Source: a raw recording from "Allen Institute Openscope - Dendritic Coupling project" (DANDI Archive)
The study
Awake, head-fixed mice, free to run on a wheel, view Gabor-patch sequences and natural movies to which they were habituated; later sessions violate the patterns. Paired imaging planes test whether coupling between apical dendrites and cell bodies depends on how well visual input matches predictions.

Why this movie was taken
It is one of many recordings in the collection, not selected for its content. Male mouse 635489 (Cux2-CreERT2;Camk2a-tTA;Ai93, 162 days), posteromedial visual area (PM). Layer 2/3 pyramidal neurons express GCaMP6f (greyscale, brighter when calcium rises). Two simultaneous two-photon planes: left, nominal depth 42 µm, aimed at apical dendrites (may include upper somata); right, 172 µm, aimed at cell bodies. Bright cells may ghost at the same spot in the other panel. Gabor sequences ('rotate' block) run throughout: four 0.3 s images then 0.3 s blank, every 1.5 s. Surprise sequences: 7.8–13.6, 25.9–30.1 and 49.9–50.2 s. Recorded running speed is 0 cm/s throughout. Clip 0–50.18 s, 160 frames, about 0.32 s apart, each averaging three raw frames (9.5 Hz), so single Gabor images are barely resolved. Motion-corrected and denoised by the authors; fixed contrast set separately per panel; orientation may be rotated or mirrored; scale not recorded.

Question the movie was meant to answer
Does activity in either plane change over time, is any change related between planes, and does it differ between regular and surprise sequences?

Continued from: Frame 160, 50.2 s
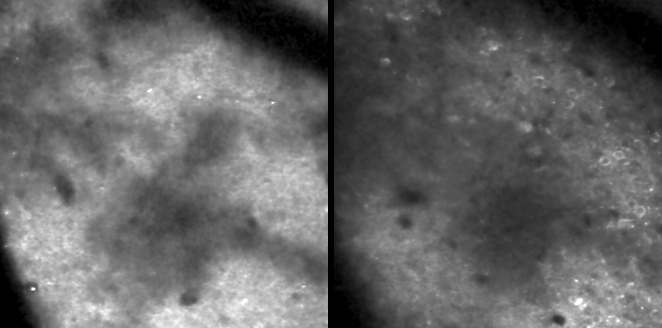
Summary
Layer 2/3 pyramidal neurons in PM are known to combine feedforward drive near the soma with feedback onto apical tufts. Spikes can travel back into the tuft, and tuft input can trigger local calcium events. GCaMP6f reports calcium in both compartments.

In this stationary mouse, activity varied on two scales. Single deep somata or profiles rose and decayed in turn, mostly within one to two seconds, as expected after short spike bursts. The strongest included 20.8, 23.0, 23.7, 28.7, 30.9 and 47.7 s. One soma fired at 2.2, 6.6, about 32–37 and 49.5 s, and another at 6.0 and 23.7 s. In the shallow plane, processes beside a static bright spot lit up at 0.6, 7.9, 23.0, 30.3 and, most intensely, 43.9 s, and many processes rose together at 38.2 s.

Beneath these events, the diffuse neuropil of both planes rose and fell together by several percent. The largest surge, at 12.6 s, reached about 8% above the median in the shallow plane and 12% in the deep plane. Summed calcium in many fine processes is the likely source, since in V1 neuropil signals are coherent over hundreds of micrometres (PMC5519560). Fine structure was preserved, so abrupt depth shifts are not needed to explain these swings, though slow drift is possible.

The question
The movie answers partly. Activity clearly changes over time in both planes, locally and as shared swings.

Two changes are related between planes. First, an elongated deep profile and a shallow punctum some distance away became active in the same frame at 4.1, 30.9, 37.9 and 47.3–47.7 s (correlation 0.71, against at most 0.47 when one trace was shifted in time). This suggests, but does not prove, compartments of one neuron. Second, the diffuse signals correlate at 0.94, but out-of-focus light and crosstalk may inflate this. Spots directly over very bright deep cells, as at 23.7 s, may be ghosts. Most other events had no visible partner.

No reliable difference between regular and surprise sequences is shown. The two largest diffuse peaks, at 12.6 and 29.4 s, fell in surprise blocks, but sequence-locked responses did not differ, and the same mouse had peaks of 10–14% in a session without violations. All four activations of the recurring pair fell in regular sequences, too few to interpret. In V1, layer 2/3 somata and apical dendrites do carry pattern-violation signals (PMC10860604), so weak effects need trial averaging.

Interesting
1. The deep and shallow pair shared all four of its clear events, and the shallow side decayed more slowly. Spikes may invade the tuft, or both processes may receive one input. In V1 layer 5 neurons, somatic and tuft transients are highly coupled (PMC6974354). Confidence in repeated co-activity is moderate to high; in one neuron, low to moderate. A z-stack or sparse labelling tracing both processes would test it.

2. Shallow processes beside the static bright spot were active five times without a consistent deep partner. This could be local tuft spikes, or bursts from an untracked soma. Confidence in repeated activity is high; in a local origin, low. Imaging that cell's soma, trunk and tuft together would separate them.

3. The neuropil swings occurred although the wheel was still. They could reflect arousal, spontaneous cortical waves or visual drive; blood-flow changes could add to them. The same mouse also showed them on a blank screen, so stimuli are not required. Confidence in a largely neural origin is moderate; in the cause, low. Pupil video and a calcium-independent fluorophore would test it.

